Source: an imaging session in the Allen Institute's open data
# A motor cortex neuron that earns the water, then fires harder when the drink is over

For 22 minutes, one neuron in a mouse's motor cortex controlled the animal's supply of water. When the neuron fired during a trial, a spout moved toward the mouth. The arrangement worked, and the mouse collected 73 rewards in 94 trials. Yet most of the neuron's largest bursts came when they could earn nothing, just after the mouse had stopped drinking.

The cell had two main occasions for firing. On one it fired alongside a group of neighbours that became active as the spout approached. On the other it opened a short sequence of different cells that followed the last lick. The first kind of activity faded while rewards were cheap and came back when they were made harder to get. The second was there from the first reward and persisted under both rules. A third set of cells, very active while the mouse waited beforehand, fell almost silent when the task began. All of this comes from one session in one animal.

## The circuit and the task

Layer 2/3 of primary motor cortex is a network of interconnected excitatory and inhibitory neurons. It combines input from the thalamus and other cortical areas and passes the result down to layer 5, which sends commands to the brainstem and spinal cord. The cells described here lay 125 micrometres deep, near the top of layer 2/3, in a head-fixed female mouse about five and a half months old. Her excitatory neurons made GCaMP6s, a protein that brightens for a second or two after a cell fires. A two-photon microscope followed 21 hand-picked cells at 19 frames per second, through four minutes of rest and then through the task. Activity is given as a percentage above each cell's baseline brightness.

One of the 21 was the conditioned neuron. After a tone, the spout stepped forward whenever this cell's brightness exceeded a threshold, and faster the brighter it became. About nine steps covered the six millimetres to the mouth. If the spout arrived within ten seconds, a lick released water. After a pause of several seconds, the next trial could start once the neuron had gone quiet. The threshold was raised once, at about trial 31.

In published work with this task, mice are given a new neuron each day. On average its activity roughly doubles within 40 trials, while most surrounding cells change little (Daie and colleagues, 2026, bioRxiv preprint). This mouse's earlier training is not recorded with the session. She succeeded on eight of her first ten trials and typically licked about a tenth of a second after the spout arrived, so she probably knew the routine.

## The neuron marks the end of a drink

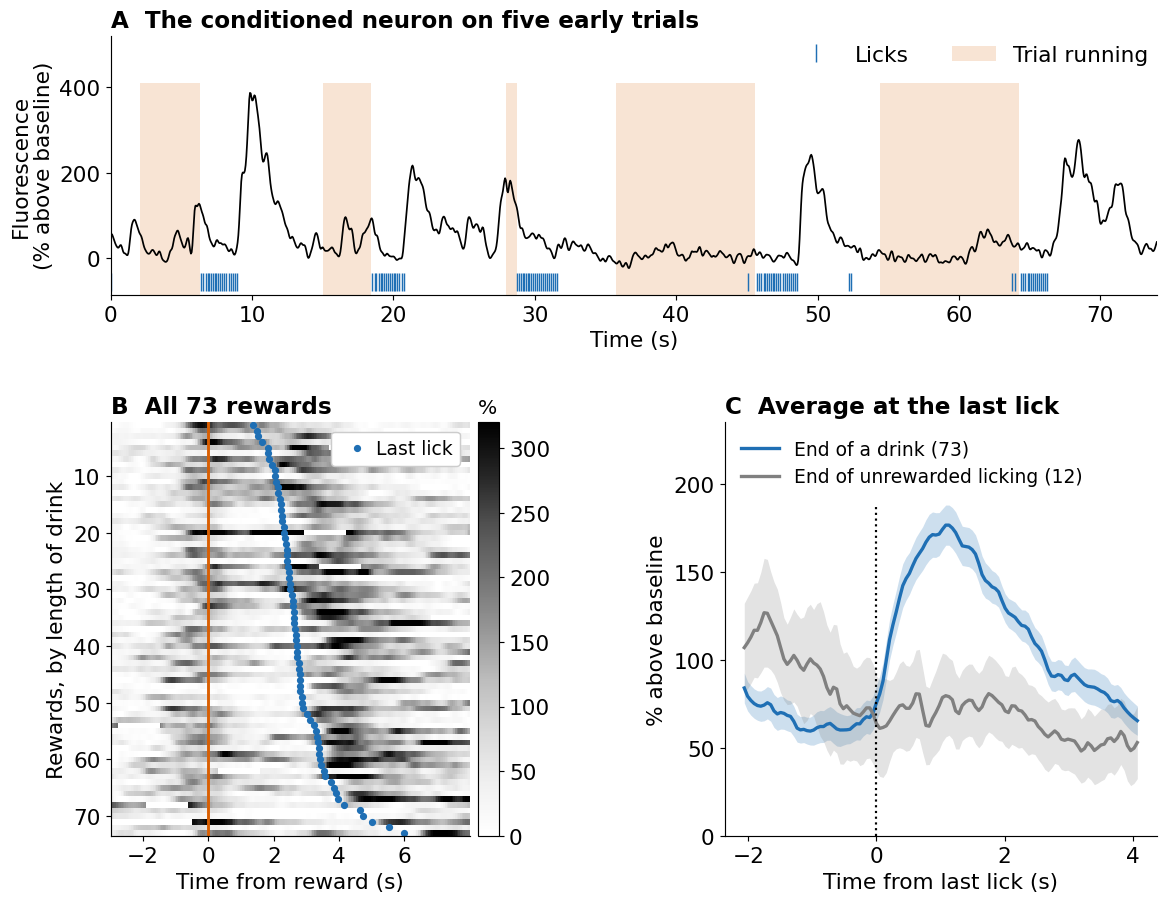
Each reward set off a run of licks, about seven per second, that lasted from 1.4 to 6.0 seconds (median 2.7). During this drink the conditioned neuron usually subsided. When the tongue stopped touching the spout, the cell's average brightness jumped from 64% to 179% above baseline. It was halfway up in 0.25 to 0.3 seconds and peaked at 1.1 seconds. The cell brightened after 62 of the 73 drinks, including the very first.

Because drinks varied in length, the end of licking can be told apart from a fixed delay after reward. In panel B, where darker means more active, the burst slides to the right with the last lick. Each extra second of drinking delayed it by 1.0 second (95% confidence range 0.7 to 1.2). This matters because the apparatus scheduled a blue light 2.25 seconds after each reward, though whether it actually shone is not recorded. In the 19 longest drinks, the cell did not rise at that moment but rose 134 percentage points when licking ended.

The end of licking could also jolt the brain or change the glow of surrounding tissue. Neither accounts for the burst. The tissue shifted by about a micrometre, and allowing for that shift left the response largely intact. The background glow, judged from the quietest cells, rose by less than 4 points while the conditioned neuron rose by 115.

Whether water is needed is unclear. Twelve unrewarded runs of licks between trials ended with almost no change on average, 3 points (panel C), but most lasted under a second and the outcomes varied widely. Four were followed by rises of 60 to 120 points, including the only run as long as a drink. The cell also burst strongly at the end of 4 of the 21 missed trials, with no licking at all.

The likeliest explanation is that the cell receives input tied to the transition out of drinking, such as closing the mouth, swallowing or resettling the paws. Signals that mark the end of licking exist elsewhere in the motor system. Cerebellar Purkinje cells change their firing just before a bout ends, and perturbing them can stop it (Gaffield and colleagues, 2022, eLife). This cortical cell rose mainly after the final lick, so it more plausibly reports the stop, or takes part in the next action, than causes the stop. Release from inhibition during drinking is another candidate, although longer drinks did not lead to higher activity afterwards.

## Most of its output earned nothing

The burst after a drink was larger than the activity that had earned that drink on 52 of 73 trials. Median peaks were 217% and 163% above baseline, with a much narrower gap once the threshold had been raised. Of the neuron's 20 largest bursts, 14 fell within three seconds of a last lick, and only two fell during a trial or in the second after the spout arrived.

Running trials took up 40% of the session but contained only 14% of the cell's above-threshold signal, the quantity that moves the spout. The three seconds after each drink took up 16% of the session and contained 43%. After 60 of the 73 drinks, the cell produced enough signal to have brought the spout all the way in again. The median was more than three times what was needed.

Part of this imbalance is built into the task. A trial ends as soon as the cell has done enough, so the tail of a winning burst falls outside it, and there is no reason to go on firing. Even with the second after arrival included, though, trials held only 24% of the signal.

The late burst also had a small cost, because the next trial had to wait for silence. The median extra wait was 1.5 seconds after a reward and 0.1 seconds after a miss. Daie and colleagues also report activity after reward that delays the next trial. Here the circuit never got rid of the burst, plausibly because a short delay is a weak teacher compared with a drop of water.

## Two groups of cells share one neuron

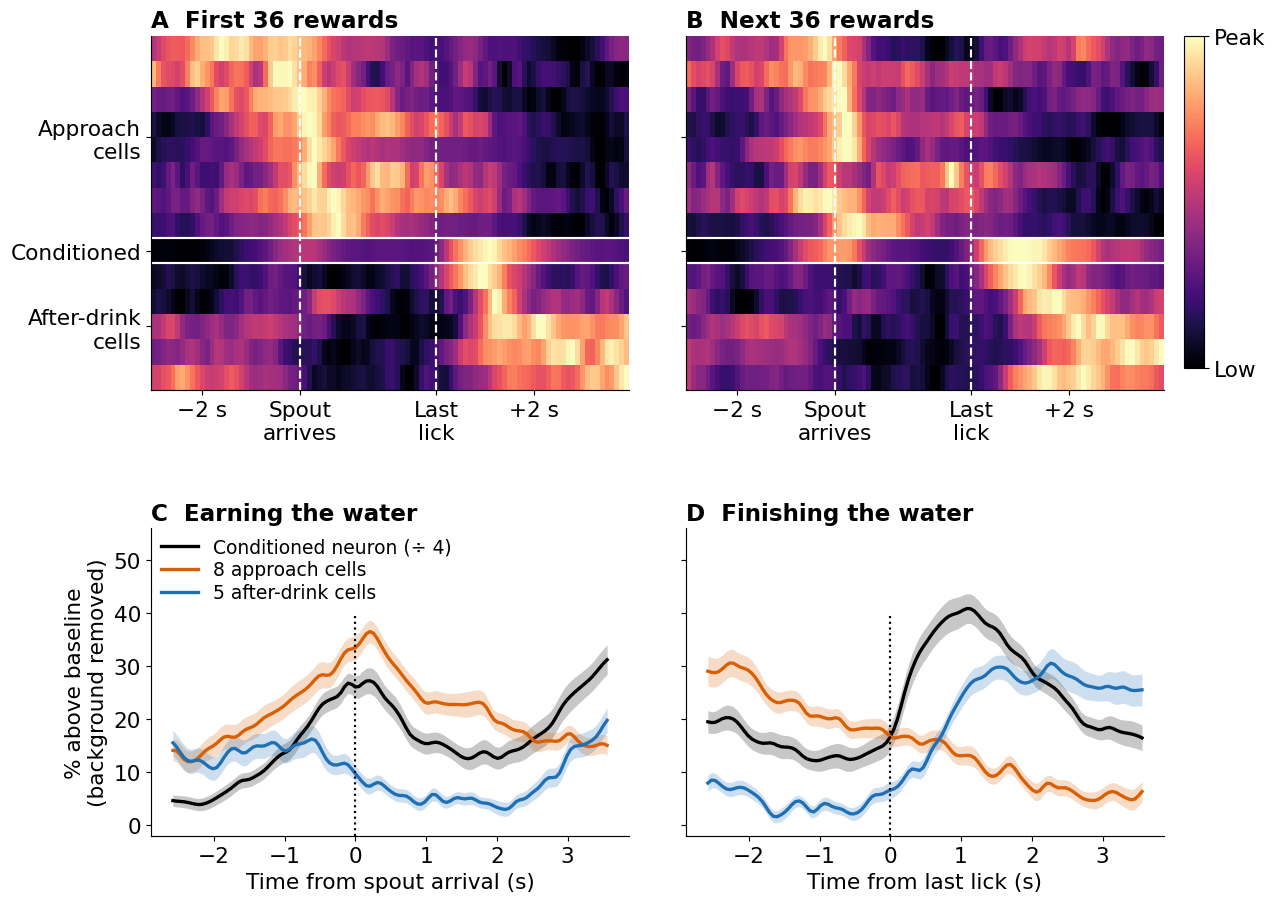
Thirteen of the other 20 cells fell into two groups. Eight "approach cells" were active around the spout's arrival. Five "after-drink cells" were low during licking and rose when it ended. Each row of the upper panels is one cell, scaled to its own range, with drinks stretched to a common length. Both groups stood out above the background glow. Only the conditioned neuron was clearly active at both times, though the task guarantees its activity during the approach.

The approach cells reached half their peak between 1.8 and 0.2 seconds before the spout arrived. The conditioned neuron sat in the middle of that range, at 0.8 seconds, so it was not the evident leader. Three approach cells also responded promptly at the start of a trial, either to the tone or to the spout's withdrawal just before it.

The after-drink cells came on in stages. The conditioned neuron and one partner were first, both halfway up at about 0.25 seconds after the last lick. Three more followed at 0.75 to 0.9 seconds, and the slowest at about 1.3 seconds. The first pair faded within a couple of seconds, while three of the later cells stayed active well into the pause. The slowest cell was the only one not demonstrably tied to the last lick as opposed to the reward.

The conditioned neuron's two kinds of burst therefore had different company. During bursts within a trial, the approach cells rose 9 points above their usual level, on top of a 9-point rise in background. During bursts after a drink, both stayed close to their usual level. The early partner did the opposite, rising 26 points with after-drink bursts and only 3 with trial bursts. The other 20 cells revealed which kind of burst was under way in 77% of 98 held-out cases, against 50% by chance. But they told the two periods apart about as well (75%) when the conditioned neuron was quiet, so they mainly signal the stage of the task.

Only the after-drink pairing clearly went beyond shared timing. From drink to drink, the partner's rise tracked the conditioned neuron's (rank correlation 0.47), as a common input would predict. The approach cells' combined activity did not track the size of the winning burst (−0.09). On ten trials when the spout crept in without a clear burst, they still rose about four-fifths as much as usual, so they probably reflect sensing the spout, preparing to lick or moving the body. The brain shifted about 0.9 micrometres one way during the approach and 0.7 micrometres the other way after the drink, as two different actions might cause.

## The cells kept their places

These roles changed little within the session. Ten of the 21 cells clearly preferred either the approach or the period after drinking during the first 36 rewards. All ten leaned the same way during the next 36. Across all 21 cells, the preferences in the two halves had a rank correlation of 0.82.

The full time course of a typical cell was almost as stable. Its two halves correlated at 0.73, compared with 0.81 for alternating trials, where slow change plays no part. The fine order was less secure. The early pair led the after-drink sequence in both halves, but the later cells swapped places, as did several approach cells.

The groups probably reflect established connections that serve familiar acts such as reaching for water and finishing it. Twenty minutes of reward for one member did not visibly reorganise them.

## The useful activity faded when rewards were cheap

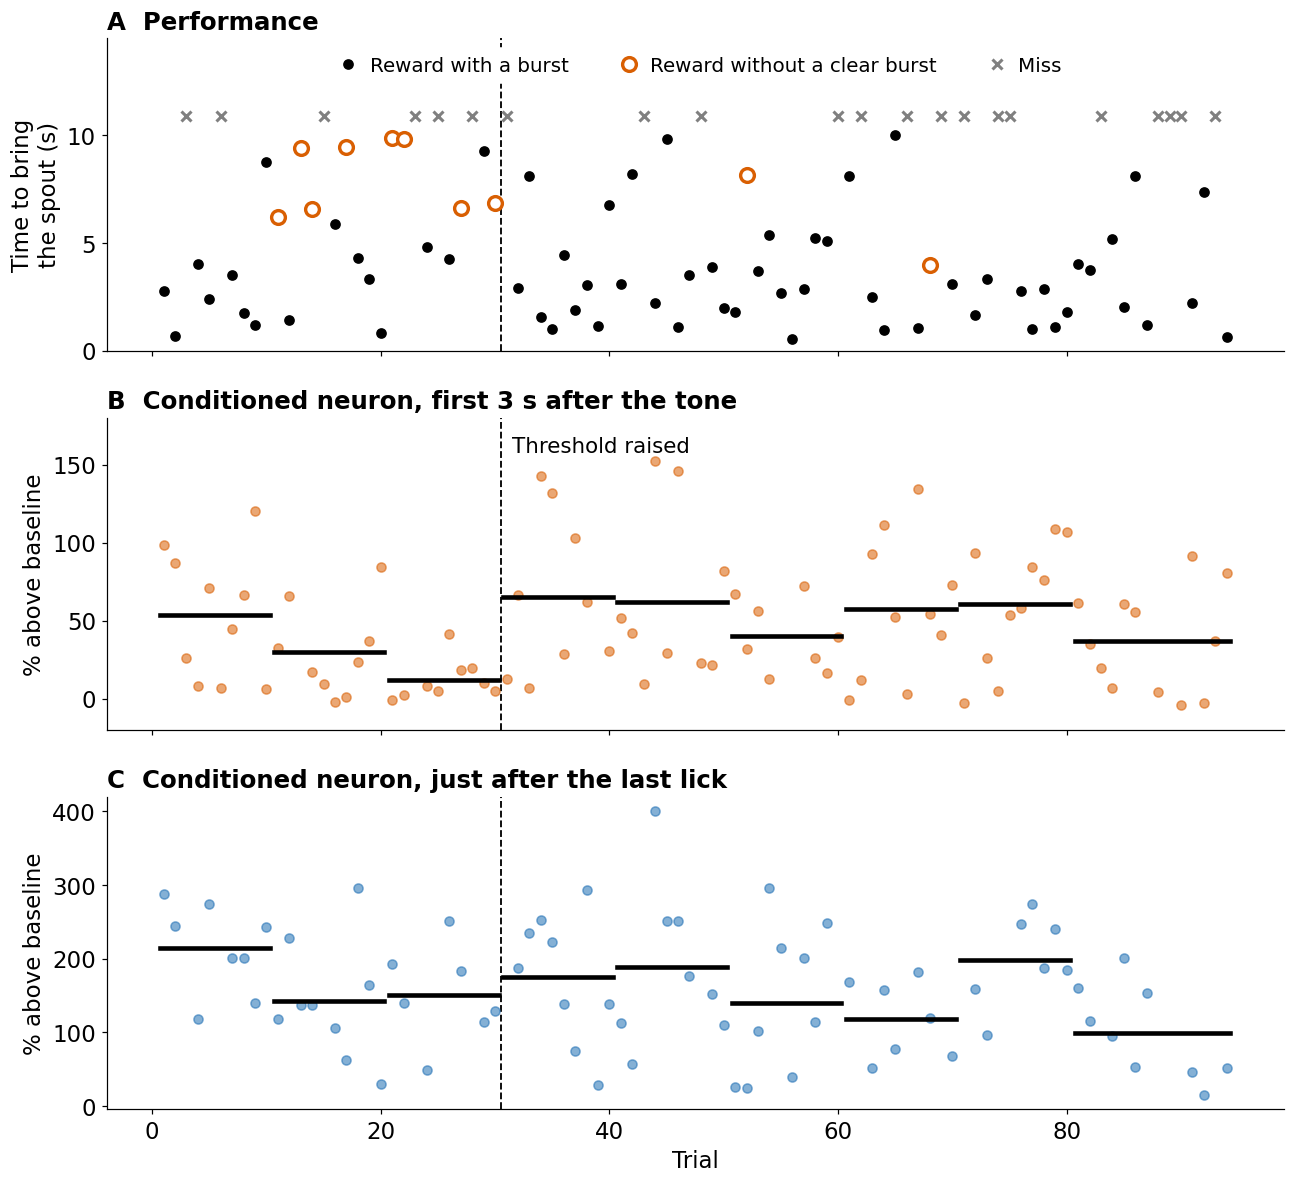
The success rate hid a large change in how rewards were won. It was 80% before the threshold was raised and 77% afterwards. But the first threshold, 34% above baseline, was low enough that a quiet cell crossed it on 11% of frames through measurement noise and small fluctuations. Given time, the spout could creep in with little help.

Under that rule the neuron's contribution dwindled. Its average activity in the three seconds after the tone fell from 53% above baseline in the first ten trials to 30% in the next ten and 12% in the ten after that (black bars in panel B). Eight of the first 24 rewards came without a clear burst, meaning that the cell never reached 80% above baseline. All eight fell between trials 11 and 30, and each took six to ten seconds.

The threshold then rose to 57% above baseline, which the quiet cell crossed on fewer than 2% of frames. The mouse missed one trial, and within the next three the neuron was bursting strongly again. Its activity after the tone averaged 65% in trials 31 to 40. Only two of the remaining 49 rewards lacked a clear burst. Although the task was now harder, the share of trials won within four seconds rose from 30% to 53%. In the first three seconds of a trial, bursts began at 0.27 per second, up from 0.1 before the change but no higher than in the first ten trials.

Between the two rules, the conditioned neuron's activity after the tone rose from 33% to 53% (p = 0.025). Only one other cell rose as much, and erratically. In the ten trials after the change, 13 of the other 20 cells also rose, but the typical neighbour gained only 4 points, so a general brightening fits poorly.

The swing may not have been confined to the rewarded activity. The after-drink response averaged 168% before the change and 152% after, but these similar averages hide a dip of its own (panel C). It fell from about 215% in the first ten trials to 145% in the next twenty, returned to 185% in the twenty after the change, and ended near 100%. That rebound was within trial-to-trial variation, so a change in one input cannot be separated from a change in the cell's overall responsiveness.

It would be too much to call this new learning. Activity under the harder rule only matched that of the first ten trials, and it sagged again near the end. There was also only one rule change, made at the cell's low point, and the step did not stand out from trial-to-trial variation without knowing when that change occurred (p = 0.16). A reasonable guess is that the mouse already had a way to drive the cell, let it lapse while waiting paid off, and resumed it when waiting stopped working.

## Starting the task changed which cells were active

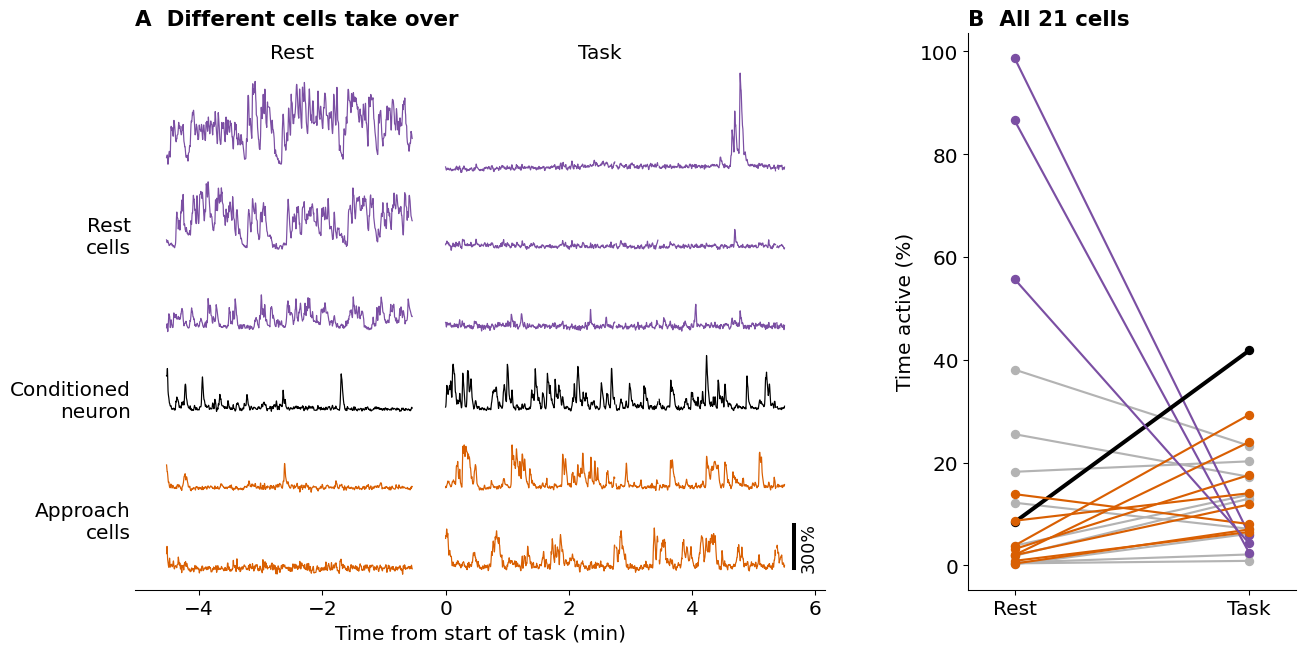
The largest change in the recording came before the day's rewards could act. During the preceding rest, three "rest cells" were active, meaning more than 50% above baseline, for 99%, 87% and 56% of the time. During the task those shares fell to 6%, 2% and 4%. The cells were already quiet when the first trial began, about half a minute after the rest recording ended. The busiest of them gave no large burst for the next four and a half minutes.

The conditioned neuron went the other way. It was active for 8% of the rest period and 42% of the task. Its large bursts rose from about one per minute to about six, and were already at seven per minute in the first ten trials. More than four-fifths of them fell between a spout's approach and the three seconds after the drink. A comparison of rest with task would make this neuron look impressively trained, although the increase was present from the outset. Allowing for a brighter background during the task, nine cells were less active at rest than in any equally long stretch of the task, and seven were more active.

A loss of focus is unlikely to explain the silence. The busiest rest cell returned in eight brief episodes during the task and reached 920% above baseline, higher than its resting peak of 610%. Three episodes began during missed trials and four in the pause after a drink. During them the conditioned neuron averaged only 21% above baseline, against 64% overall. The same opposition appeared within the rest period, when the rest cells and the conditioned neuron correlated at −0.35.

In layer 5 of mouse motor cortex, the change from quiet waking to movement is known to suppress some neurons and excite others, through altered network input and noradrenaline (Schiemann and colleagues, 2015, Cell Reports). A similar switch may operate here in the upper layer. The rest cells might instead encode a posture that the mouse abandoned once water was on offer. Pupil size and limb position were not available to separate these ideas, and hand-picked cells cannot show how common either type is.

## What the session suggests

This neuron burst about six times as often in the task as at rest, mostly while earning water or just after finishing it. The end of a drink brought its largest bursts. The smaller component that moved the spout faded and then recovered, possibly in response to the stricter rule. If this picture holds more widely, controlling a device with a cortical neuron means borrowing a cell that goes on doing its other work. The most useful next observation would be what the mouse does with her jaw and paws in the quarter of a second after her last lick.

